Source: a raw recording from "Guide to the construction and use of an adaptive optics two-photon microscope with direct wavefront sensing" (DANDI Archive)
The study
Tissue distorts the two-photon excitation beam and degrades resolution at depth. The authors built a microscope that measures the wavefront using a guide star from red-shifted dye in the blood serum, and alters the incident beam with adaptive optics. Demonstration recordings in living mouse barrel (whisker) cortex test whether fine neuronal structures and their activity can be resolved in deep layers.

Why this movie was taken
It is one demonstration recording, of thalamocortical axons and boutons in layer 4 of a 70-day-old wild-type male C57BL/6 mouse. The single grey panel shows iGluSnFR3 (970 nm excitation), which brightens briefly where glutamate is released. '5hz' in the file name is probably the whisker stimulation rate; no stimulus type or times are stored. The clip is an excerpt (raw frames 2455-4054 of 14873, acquired at 248 frames/s). Eight raw frames are averaged per movie frame, about 32 ms each, so faster changes are blurred. It lasts 6.4 s; the field is about 30 x 14.5 µm, smoothed and enlarged 4x, with fixed contrast. No motion or bleaching correction was added.

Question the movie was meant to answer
Can individual axons and boutons be resolved in layer 4, and does their glutamate signal change over time, where and with what timing?

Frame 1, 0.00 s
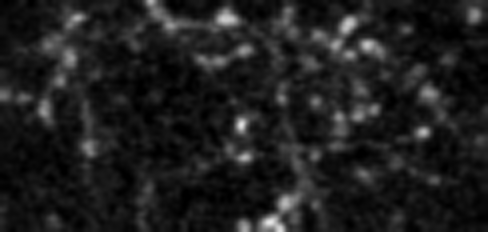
Thalamocortical axons carry whisker information from the thalamus (mainly VPM) into layer 4 of barrel cortex, where their branches form strings of boutons that excite local neurons. When a spike invades a bouton, calcium entry can trigger vesicle fusion. Glutamate then crosses the cleft within a millisecond and is cleared by diffusion and astrocyte transporters. iGluSnFR3, displayed on the outer face of the axon membrane, should brighten briefly near release and decay over tens of milliseconds, so each 32 ms frame blurs the rise. The recording probes whether single boutons release together, as expected if a whisker volley recruits many axons, or independently, since release at each site is probabilistic.

In this plane, the labelled axons appear as thin shafts joining swellings roughly 1 µm across, the expected form of en passant boutons. One branch carries a chain of them a couple of micrometres apart, while isolated spots are probably boutons whose shafts leave the focal plane. Unlabelled dendrites, somata and glia presumably fill the dark spaces between. One compact bouton in the close-up outshines its neighbours, but a single frame cannot separate release from a higher baseline, because swellings hold more sensor-bearing membrane than shafts. The activity state is therefore still undetermined.

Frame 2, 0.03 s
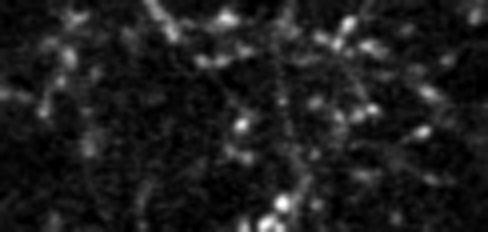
One bouton, just above the bright cluster at the lower end of the central shaft, probably released glutamate between these frames. Its iGluSnFR3 signal rises by more than a third within about 32 ms, the largest gain of any swelling, and it becomes compact and round. Neighbours a micrometre or two away rise far less, and the isolated left bouton and the upper-right boutons do not rise, so release was local rather than a volley recruiting the whole field. That would fit fusion at one terminal, whether spontaneous or after a spike confined to its own axon.

The evidence is still limited to one step. The bright bouton beside the middle of the central shaft, seen in the close-up, changes only within its noise and shows no release of its own. Several thin shafts change in contrast, as expected from few photons, and the axons do not shift sideways measurably. A small move in depth could still have sharpened the brightened bouton. A true release signal should decay over the next few frames while the bouton keeps its shape; a lasting increase would favour a focus shift.

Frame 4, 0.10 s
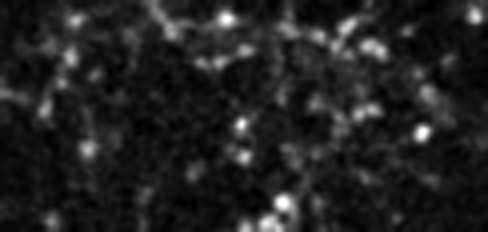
Two release patterns overlap here: a small group of boutons has been active since the start, and a wider thalamic volley begins by the end of the interval. The bouton above the lower cluster stays bright through 0.06 and 0.10 s, and a swelling at the bend of the oblique shaft, about 13 µm away, flashes with it at 0.06 s. The terminals between them do not join in, so these two probably share an axon, or two axons fired together. A signal held for about 100 ms suggests several spikes in a row, since one fusion event should rise within milliseconds and then fall.

An isolated bouton toward the right also climbs, weakly at 0.06 s and clearly at 0.10 s, so it may have fired before the rest or released twice. At 0.10 s the isolated left bouton doubles its iGluSnFR3 signal, and the large bouton beside the oblique shaft and one in the upper right corner rise with it. These lie on separate branches, as a volley shared by many axons would produce. The axons hold their position, so sideways movement is not the cause; thin shafts flicker mainly because few photons reach each frame.

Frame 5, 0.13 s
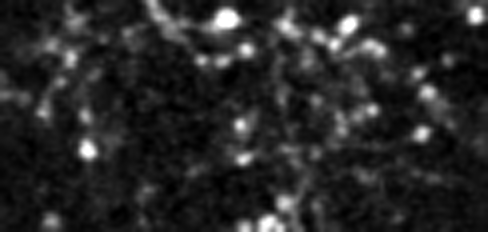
A thalamic volley now drives glutamate release at terminals across the whole field. The isolated left bouton, the upper-right pair, the last bouton of the three-bouton chain, a swelling at the upper end of the central shaft and the upper right corner bouton all rise in one 32 ms frame, several continuing a rise that began at 0.10 s. The large bouton beside the oblique shaft reaches the top of the display range, so its true peak is hidden. Spikes arriving almost together in many VPM axons would do this, with some terminals failing to release.

A second swelling about 2 µm above the left bouton nearly triples its signal at the same moment. It lies on the same thin shaft, so one spike probably opened release at both. Two boutons fall instead: the one above the lower cluster and the isolated right-hand bouton. Both had brightened before the volley, so their fall looks like clearance after their own earlier release rather than movement. A common decay among the newly bright boutons would confirm this.

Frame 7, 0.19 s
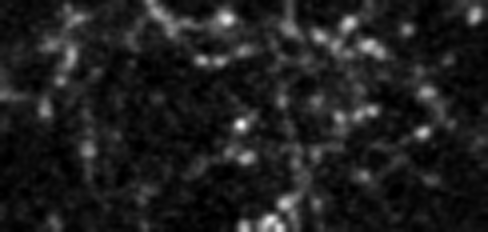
The shared decay that confirms glutamate release now appears: terminals that brightened together at 0.13 s fade together while staying in place. The isolated left bouton and the last bouton of the three-bouton chain lose more than half of their gain in the first 32 ms and nearly all of it by 0.19 s. The large bouton beside the oblique shaft stays near the top of the display range at 0.16 s and falls only by 0.19 s, so it released more or cleared more slowly. This fits brief release followed by glutamate clearance and unbinding from iGluSnFR3; the sensor itself can slow the apparent decay by holding glutamate (PMC7255799).

The middle bouton of the chain rose modestly and falls with the volley, while the first fades only slightly, so neighbours on what looks like one axon respond unequally, perhaps because fusion failed at some sites. The bouton beside the central shaft stays bright and flickers, suggesting a high baseline. A near-synchronous thalamic volley is the best explanation; if 5 Hz whisker stimulation drives it, the same boutons should brighten again roughly 200 ms after that peak.

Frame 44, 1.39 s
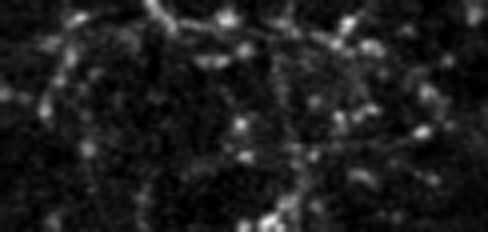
The thalamic axons keep delivering volleys about every 200 ms through this interval, as 5 Hz whisker stimulation would drive them. The isolated left bouton flashes at 0.32, 0.52, 0.71, 0.90, 1.13 and 1.32 s, each time to more than twice its resting iGluSnFR3 signal, and most large boutons across the field rise with it. Each volley is largely over within about 65 ms of its peak, and by 1.39 s the terminals are again near rest. Clearance therefore finishes well before the next volley arrives.

Release varies from site to site and volley to volley. The last bouton of the three-bouton chain responds clearly to most volleys but barely at 0.90 s, the middle one is strong at 0.52 s and weak at 1.32 s, and the first shows no clear response. Fusion probably succeeds on some spikes and fails on others, at a different rate in each bouton. The bouton beside the central shaft slowly loses about a quarter of its signal with no clear volley peak. The right-hand bouton is already bright at 1.29 s, one frame before most others, so its axon may have fired slightly earlier or independently. The axons otherwise keep their layout.

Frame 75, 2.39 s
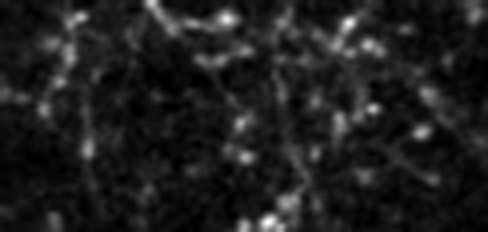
Volleys continue on the 200 ms rhythm, but two terminals also fire together off that rhythm, so not every axon here follows the shared drive. The isolated left bouton, the upper-right pair and the large bouton beside the oblique shaft release at 1.52, 1.71, 1.90, 2.13 and 2.32 s, and by 2.39 s they approach baseline. At 1.87 s, while these are still dark, the bouton above the lower cluster and the one at the bend of the oblique shaft both jump to about twice their resting signal. They then take about 130 ms to decay. The same pair flashed at 0.03-0.10 s and otherwise hardly answers the volleys. Most likely they sit on one axon tuned to another input or firing spontaneously, and the long signal suggests a short run of spikes.

Within the three-bouton chain the last bouton responds strongly at 1.52, 1.71 and 2.13 s but weakly at 1.90 and 2.32 s, and the middle one is strongest at 1.52 and 2.13 s. Such variation fits probabilistic fusion. The volley at 2.13 s straddles two frames, so its lower peak at the left bouton overstates any weakening. The right-hand bouton does not clearly lead at 2.32 s.

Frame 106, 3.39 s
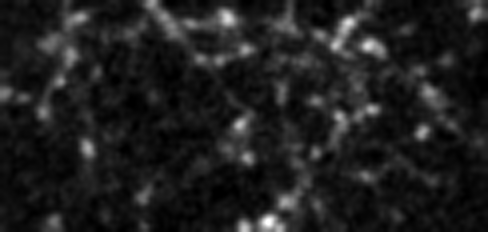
The rhythmic volleys go on while a second group of terminals fires a longer burst of its own. At 2.45 s, when the isolated left bouton is dark, the isolated right-hand bouton doubles its iGluSnFR3 signal and holds it for about 130 ms, through the volley at 2.52 s. A bouton left of the central shaft, apparently joined to it by a thin transverse shaft, brightens with it, as do the bouton above the lower cluster and the one at the oblique bend. Sustained release of this kind suggests several closely spaced spikes, perhaps a thalamic burst, though spikes are not recorded. Their partial overlap suggests two or more axons that sometimes fire together outside the stimulus rhythm.

The shared volleys arrive at 2.52, 2.71, 2.94, 3.13 and 3.32 s. At 3.32 s the large bouton beside the oblique shaft, the upper-right boutons and the left bouton jump together, and all are near their earlier pattern by 3.39 s. The upper bouton of the upper-right pair responds only weakly at 2.71 s, so even a reliable terminal sometimes releases little. In the chain, the middle and last boutons both respond clearly at 3.32 s. A small bouton just right of the central shaft also flashes then, while the bright one on the shaft's other side shows no clear peak.

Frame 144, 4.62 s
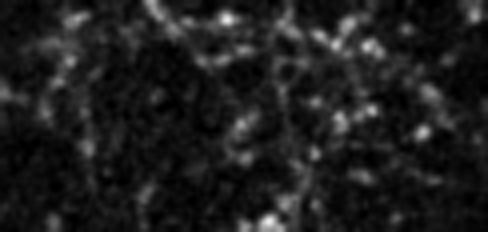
Six more volleys reach the terminals, at 3.52, 3.71, 3.91, 4.13, 4.32 and 4.52 s, and the last recruits the most boutons so far. At 4.52 s iGluSnFR3 jumps at the large bouton beside the oblique shaft, the last and middle boutons of the chain, the upper-right pair and several left-hand boutons. The isolated left bouton lights up with two swellings above it along one thin shaft, so a single spike probably triggered release at several en passant sites. By 4.62 s the axons are near their resting state again.

Reliable terminals fail on different volleys: the large bouton barely responds at 4.13 s and the upper bouton of the upper-right pair only weakly at 4.32 s, while others fire. That points to local fusion failures rather than a missed volley. At 4.20-4.23 s, between volleys, the right-hand bouton and the pair at the oblique bend and above the lower cluster flash again while the left bouton stays dark, repeating the off-rhythm activity. The right-hand bouton is also bright at 4.49 s, one frame before the volley. Extra spikes in its axon could explain such leads without a fixed earlier latency.

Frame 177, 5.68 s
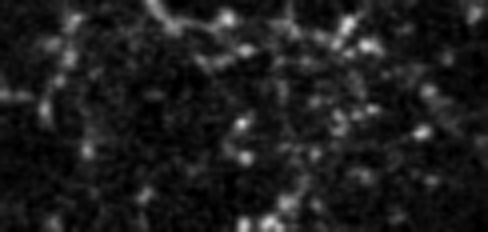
The thalamocortical terminals answer five further volleys, at 4.71, 4.91, 5.13, 5.33 and 5.52 s, keeping the 200 ms spacing. At 5.52 s iGluSnFR3 jumps in the large bouton beside the oblique shaft, both boutons of the upper-right pair, the isolated left bouton and the beaded left branch. Most of the gain is gone by 5.58 s, and the terminals stay near baseline to now, just before the next volley would be due.

The three-bouton chain shows how unevenly neighbours release. The last bouton responds to every volley here, more weakly at some. The middle one is weak or silent at 4.91, 5.13 and 5.33 s and then flashes at 5.52 s to its brightest so far, while the first stays dim. If these boutons share an axon, the spike arrives and fusion fails at some of them. The large bouton and a swelling at the upper end of the central shaft are bright again about 100 ms after the 5.33 s volley, perhaps from an extra spike. The right-hand bouton brightens with the volleys, not before them, and the off-rhythm pair stays quiet. The bouton beside the central shaft still shows no clear volley-locked peak.

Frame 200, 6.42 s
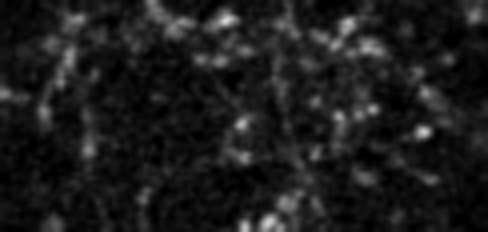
The volleys continue to the end of the recording, at 5.71, 5.91, 6.13 and 6.33 s, so the thalamic drive skips no 200 ms cycle here. At 6.33 s iGluSnFR3 jumps in the upper bouton of the upper-right pair, the isolated left bouton, the last bouton of the chain and, more modestly, the large bouton beside the oblique shaft. Most are near baseline now, as clearance and unbinding predict. The 6.13 s volley is weaker: about half of the boutons measured respond clearly and the left bouton gives its smallest flash. Part of this is sampling, because the volley straddles two frames, but release was probably lower too.

The isolated right-hand bouton fails to respond at 5.91 s, then brightens at 6.29 s, one frame before most others, peaks with them and stays bright a frame longer. It leads on only a few volleys, and averaged over the movie its rise cannot be separated from that of the left bouton. A fixed shorter latency is therefore unlikely; extra spikes in its axon, like its earlier off-rhythm flashes, explain both the occasional lead and the longer signal.

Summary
Thalamocortical axons carry whisker signals into layer 4 through strings of boutons. A spike opens calcium channels, vesicles fuse, and iGluSnFR3 on the axon surface reports the glutamate until it is cleared. Here the axons kept their layout for 6.4 s, without measurable sideways movement, while volleys of release arrived every 200 ms. There were 32 volleys, from 0.13 to 6.33 s, and no cycle was skipped: 8 to 15 of 15 responsive boutons brightened clearly each time. Typical boutons stayed above half of their peak for about 40-55 ms, a figure widened by the 32 ms averaging. The rhythm matches 5.0 Hz, so thalamic spikes locked to whisker stimulation are the likely drive; in other work, thalamocortical boutons followed rhythmic whisker air puffs in the same time-locked way (PMC10250197).

A few boutons also fired off this rhythm. The bouton above the lower cluster and one at the bend of the oblique shaft, 13 µm apart, flashed together at 0.03-0.10, 1.87, 2.45 and 4.20-4.23 s, and hardly answered the volleys. The isolated right-hand bouton followed many volleys but had extra flashes, including one held from 2.45 to 2.55 s.

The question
The movie answers mostly yes. Boutons about 1 µm across and many connecting shafts are resolved, though tracing which boutons share an axon is uncertain where shafts fade. Glutamate signals clearly change: compare 0.00 with 0.13 s, when the large bouton beside the oblique shaft, the upper-right boutons and the isolated left bouton brighten far more than most shafts. The 5 Hz timing holds across the field, and the compared boutons rise within about 10 ms of one another on average. Stimulus locking remains inferred because no stimulus times are stored, 32 ms averaging hides the true rise, and the largest peaks are clipped by the display.

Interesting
First, the isolated left bouton responded on all 32 volleys. Thalamocortical synapses depress when stimulated from rest but are already depressed during ongoing activity (PMC4763074). The excerpt starts about 10 s into the recording, so a steady state is plausible if stimulation had begun by then; several release sites would also help. The summed field response was about 12% smaller over the last eight volleys than the first eight, so slight fading is possible. Volleys that straddle two frames look weaker, which partly explains the low peaks at 2.13, 4.13 and 6.13 s. I am confident of the reliability, less so of the amplitudes. Raw frames from the first stimulus onward would test this.

Second, the three-bouton chain responds unequally: the last bouton clearly on 30 of 32 volleys, the middle on 19, and the first on 2, little above its background rate. Release efficacy is known to vary among boutons of one axon in cultured hippocampal neurons (PMC3457933), so different fusion probabilities are likely. The middle and last boutons still tend to be strong together (correlation about 0.4), so part of the variation is shared, perhaps through spike number or sampling. Axonal calcium imaging to confirm spike arrival would separate these.

Third, the off-rhythm flashes suggest axons with other inputs or spontaneous spikes, and their length suggests short bursts. I am confident that the paired flashes are real, less so that each pair is one axon. They also explain why the right-hand bouton occasionally leads by a frame: on average its rise is not separable from the left bouton's, and other work found no latency differences among thalamocortical boutons at 5 Hz (PMC10250197). The bouton beside the central shaft barely responds, perhaps because it belongs to an axon tuned to another whisker. Single-whisker stimulation, aligned to the unaveraged 248 Hz frames, would test this.

